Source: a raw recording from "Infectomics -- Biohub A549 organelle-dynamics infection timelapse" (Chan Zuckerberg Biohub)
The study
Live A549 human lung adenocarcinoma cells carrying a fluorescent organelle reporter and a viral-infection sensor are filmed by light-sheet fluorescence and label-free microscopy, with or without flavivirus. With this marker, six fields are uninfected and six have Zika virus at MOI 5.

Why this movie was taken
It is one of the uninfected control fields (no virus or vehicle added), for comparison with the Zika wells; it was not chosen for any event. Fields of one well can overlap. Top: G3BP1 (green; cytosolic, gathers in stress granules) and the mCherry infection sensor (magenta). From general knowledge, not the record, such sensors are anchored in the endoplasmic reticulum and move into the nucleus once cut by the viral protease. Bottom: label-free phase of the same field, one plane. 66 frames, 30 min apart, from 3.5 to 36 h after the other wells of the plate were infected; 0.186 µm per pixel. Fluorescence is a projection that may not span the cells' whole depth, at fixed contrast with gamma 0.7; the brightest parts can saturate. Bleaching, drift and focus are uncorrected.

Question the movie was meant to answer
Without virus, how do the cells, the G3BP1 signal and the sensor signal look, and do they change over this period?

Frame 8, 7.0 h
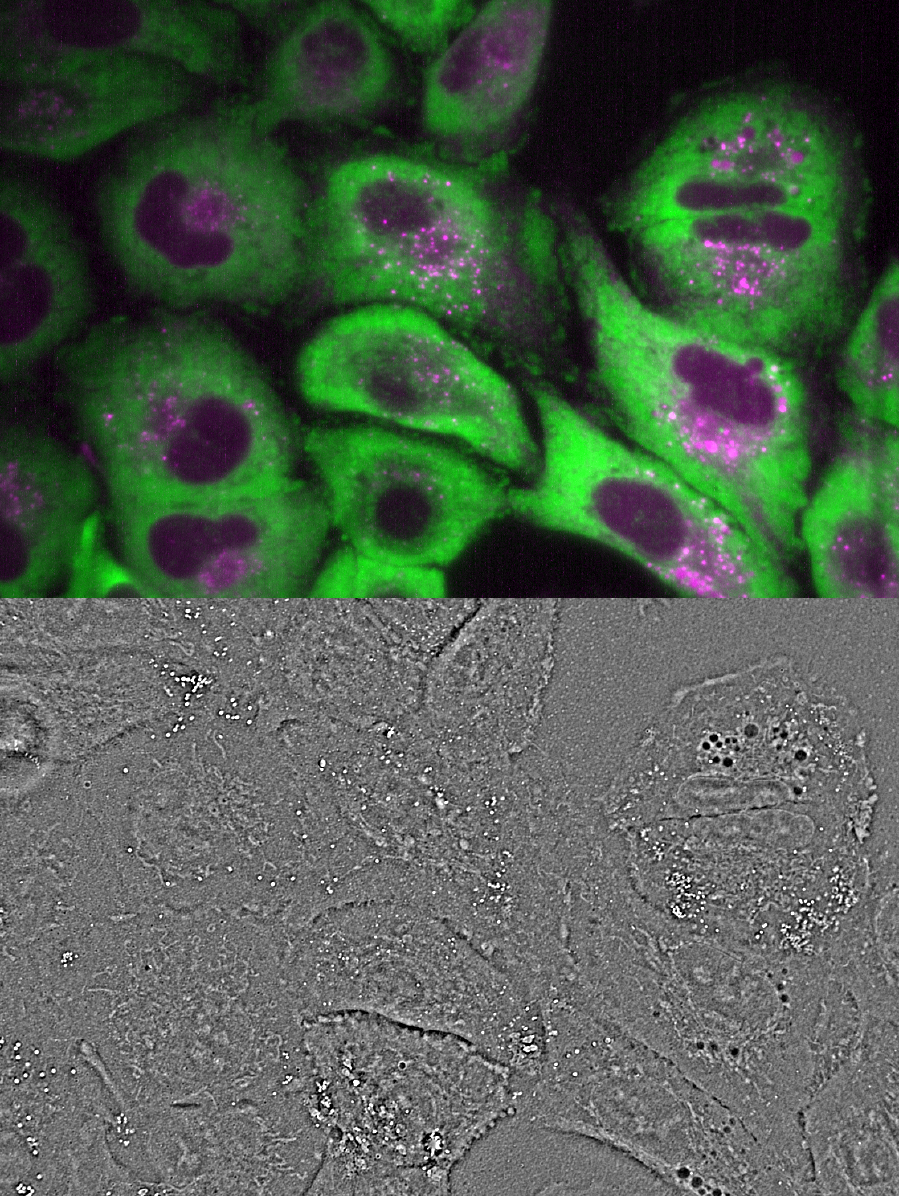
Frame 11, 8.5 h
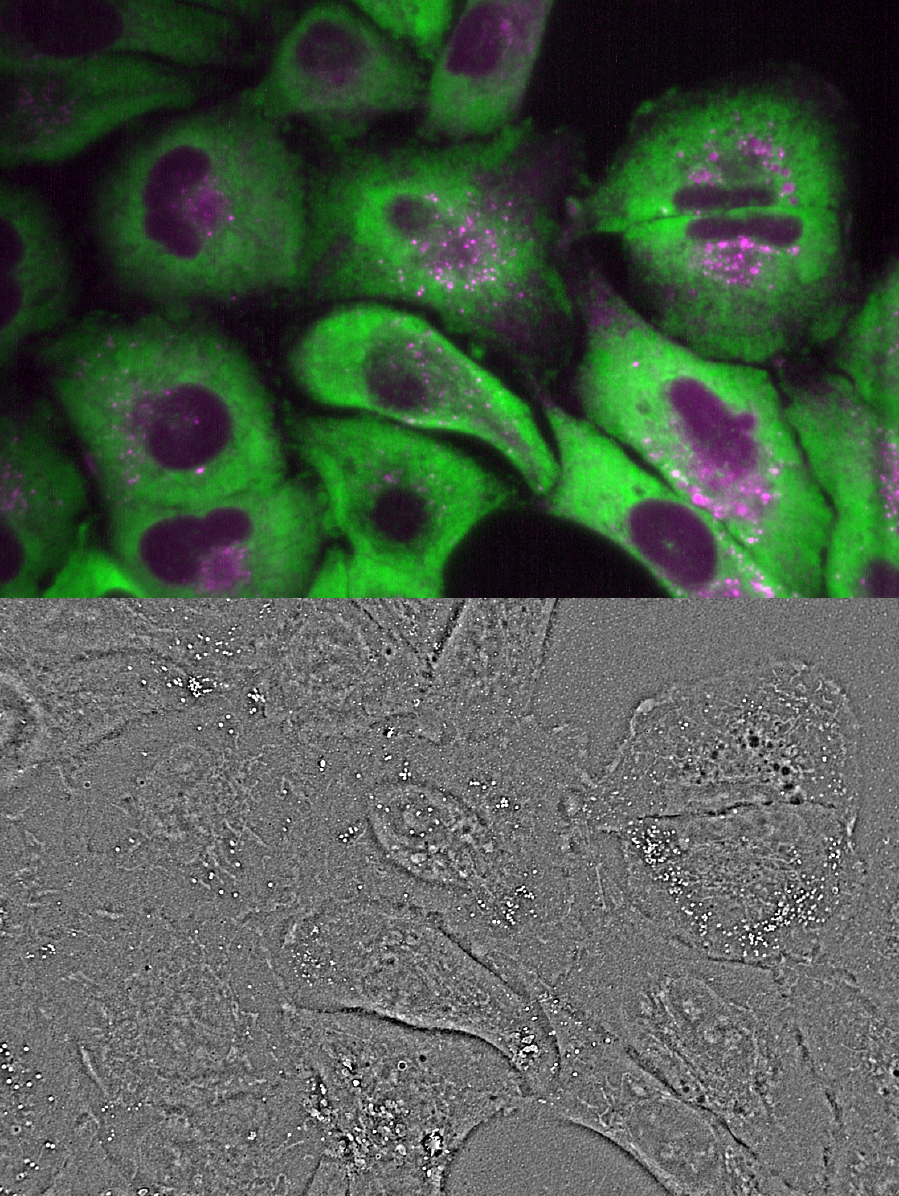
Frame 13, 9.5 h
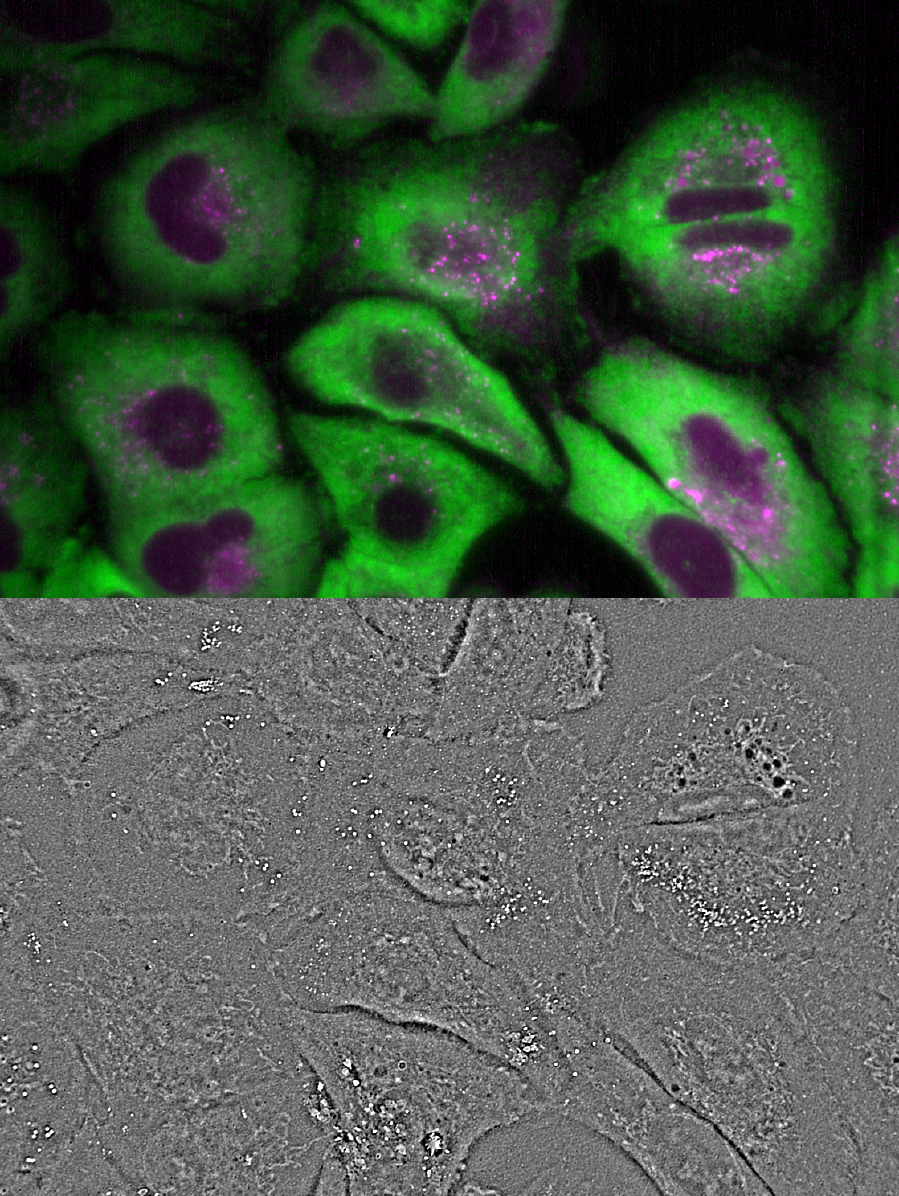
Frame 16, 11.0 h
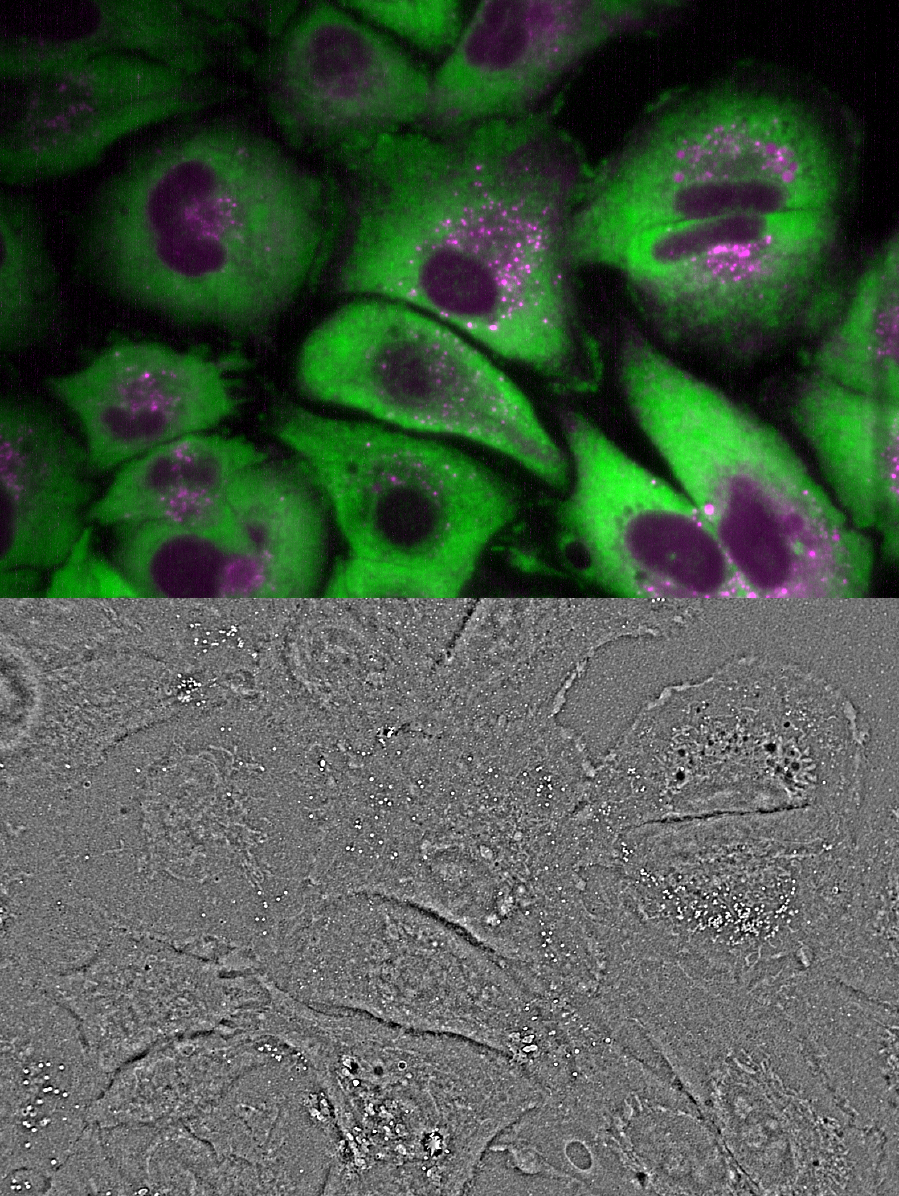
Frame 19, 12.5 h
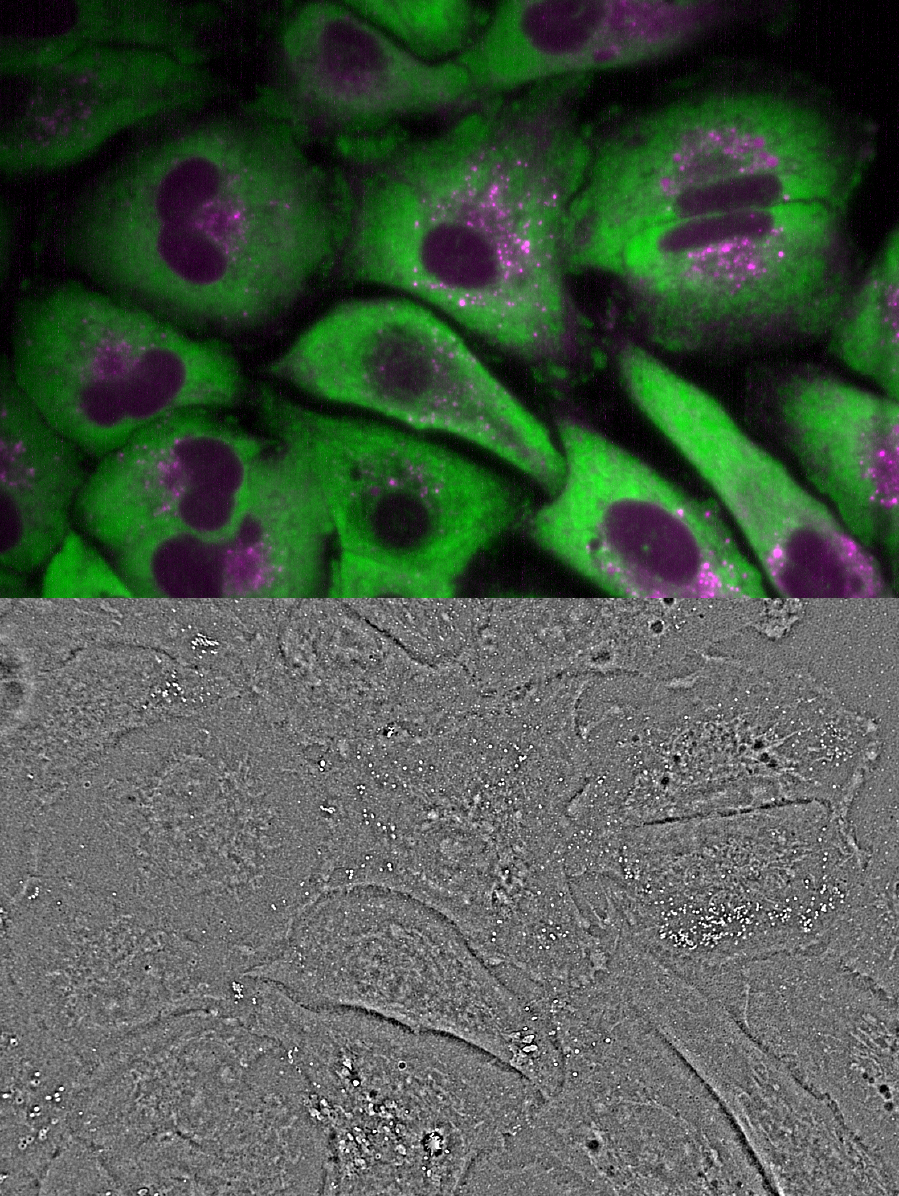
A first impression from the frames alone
Reversible nuclear notches follow the sensor cluster, turn with it and re-form in daughter cells. Seen: nuclei notch beside puncta, rotate with the notch still occupied, become smooth when puncta loosen, and daughters of the horseshoe cell start smooth and then notch. One crescent nearly pinches into two lobes at 33 h and rejoins. Inference: a centrosome-Golgi territory presses a soft nucleus; near-pinching might be read as binucleation in still images.

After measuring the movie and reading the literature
Nuclear dents usually face a perinuclear cluster
In uninfected lung cancer cells, dents in the nucleus mostly face a cluster of bright spots beside it (20 of 22 tracks in the main movie) and turn with that cluster, but whether the cluster makes the dent is untested.

What could not be tested comes first. No centrosome, Golgi, lamin or microtubule marker is present, depth is projected away, and nothing was perturbed, so cause and mechanism stay open.

Many A549 nuclei here are beans, crescents or, once, a horseshoe, and the dent usually holds the sensor puncta. Outlining nuclei from G3BP1 alone, I found that 79% of notches at least 0.93 µm deep lay within 45° of the cluster and 3% opposite, with 20 of 22 main-movie tracks agreeing. The result held when the cluster was measured only outside the nuclear hull and at a stricter threshold. It is strong in one other field of the same well (26/27 tracks), weaker in a second (29/37, fading to 42% against 26% at a loose threshold), and borderline in the Zika field (10/12, or 8/12 by track medians).

Dent and cluster turn together: over four hours their angle changes correlate at 0.70 across 51 tracks, a value inflated because only notches on the cluster side entered. The horseshoe nucleus turned about 90° around frames 24-27 with its notch filled. It also had a far-side notch without a cluster early on. Steps coincide within 30 min, so neither leads.

Other parts of the first reading weaken. Depth does not follow compactness (r 0.07); the one clear smoothing, at frame 34, came 30 min before a mitotic figure, so entry into mitosis is the simpler cause, from one case. The Golgi is known to spread around the nucleus before division in RPE1 cells. The pinch at 33 h is not confirmed: the neck estimate is noisy, and was already narrow hours earlier.

Both daughters of the horseshoe cell began near smooth and notched on the cluster side within roughly 1.5-3 h, shallowly and with fluctuation at first. A third post-mitotic nucleus was already notched at about 1 h. So re-formation is seen in one division, not shown as a rule.

The projection could contribute. Green in the notch is intermediate (0.35), as a lobe lying under cytoplasm would give, but green at the cluster outside the nucleus is lowered too (0.39-0.51). Display gamma and averaging in time do not explain a dent that follows the cluster, but spurs from the G3BP1-poor cluster affect some outlines.

The nearest paper opened describes dynein-dependent kidney-shaped nuclei around the cytomegalovirus assembly compartment; neutrophil lobing also needs microtubules and dynein. What is left as new is the counted coupling over time in uninfected cells, a useful baseline rather than a new mechanism. The record does not mention it.

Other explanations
1. Organelles settle in a dent set by other causes and turn with the nucleus. As likely as pressing. For: zero lag, depth independent of compactness, a far-side notch without a cluster. Against: 2 of 3 post-mitotic nuclei began near smooth with the cluster already beside them; the third was notched at about 1 h.

2. Overlap in z: the projection lays the cluster over or under a lobe, or shows a tilted or folded nucleus. About 15% as main cause. For: green 0.35 in the notch. Against: green at the cluster outside the nucleus is also lowered (median 0.51 main, 0.48 other5, 0.39 other3, 0.44 other6), so the cluster itself lowers G3BP1 signal; notches remain at the strict threshold. Needs 3D.

3. Segmentation spurs at the G3BP1-poor cluster making false concavities: about 10-15%. For: spurs are visible in some outlines and the effect weakens at the 50% threshold. Against: notches are plain by eye in green alone.

4. Two nuclei read as one horseshoe: under 5%; one outline persists and the cell divides into two cells with one nucleus each.

5. Virus as cause: unlikely, seen without virus. Sensor expression as cause: not tested.

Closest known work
Nearest: PMC3447744 (opened, a check, passages): review of HCMV-infected cells with a kidney-shaped nucleus wrapped around a juxtanuclear assembly compartment on the MTOC, attributed to dynein. Same: concave nucleus around a juxtanuclear membrane cluster. Differs: virus-driven. What is left as new: uninfected cells, the angular coupling counted over time, and one division followed.

PMC8019731 (opened, a check, passages): microtubules and dynein needed for neutrophil hypersegmentation; microtubules from the MTOC run between lobes; recalls prophase invagination beside the MTOC. Differs: neutrophils, perturbation-based.

PMC7290758 (opened, a check, passages): Golgi compact in G1, spread round the nucleus by G2, two compact bodies before mitosis (RPE1). A possible reason for loosening before division; no notch in the passages read.

PMC8307450 (opened, a check, passages): farnesyltransferase-inhibitor donut nuclei from a centrosome-separation defect (citing Verstraeten 2011). Different origin.

PMC7725499, PMC12863304 (not opened, search openings only): Golgi-nuclear-envelope tethering by AKAP6; paclitaxel-induced interphase nuclear aberrations via SUN2.

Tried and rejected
First segmentation (45% threshold) swallowed the cluster into the nucleus; replaced, spurs remain in some cells. The four-movie feature run returned no result; rerun per movie, Zika limited to frames 1-29. Phase gave no usable nuclear outlines. Tests of a lead (depth against spread, one-sidedness and distance; angle steps) found none. The depth test has no positive control, so a lead under 30 min or one hidden by noisy depth is not excluded. The neck series does not prove pinching. No test against a nuclear long-axis effect beyond comparing the near and far sides. The last literature search was refused. No tool calls remained for more tests after the first submission; this version corrects numbers misread from checks.

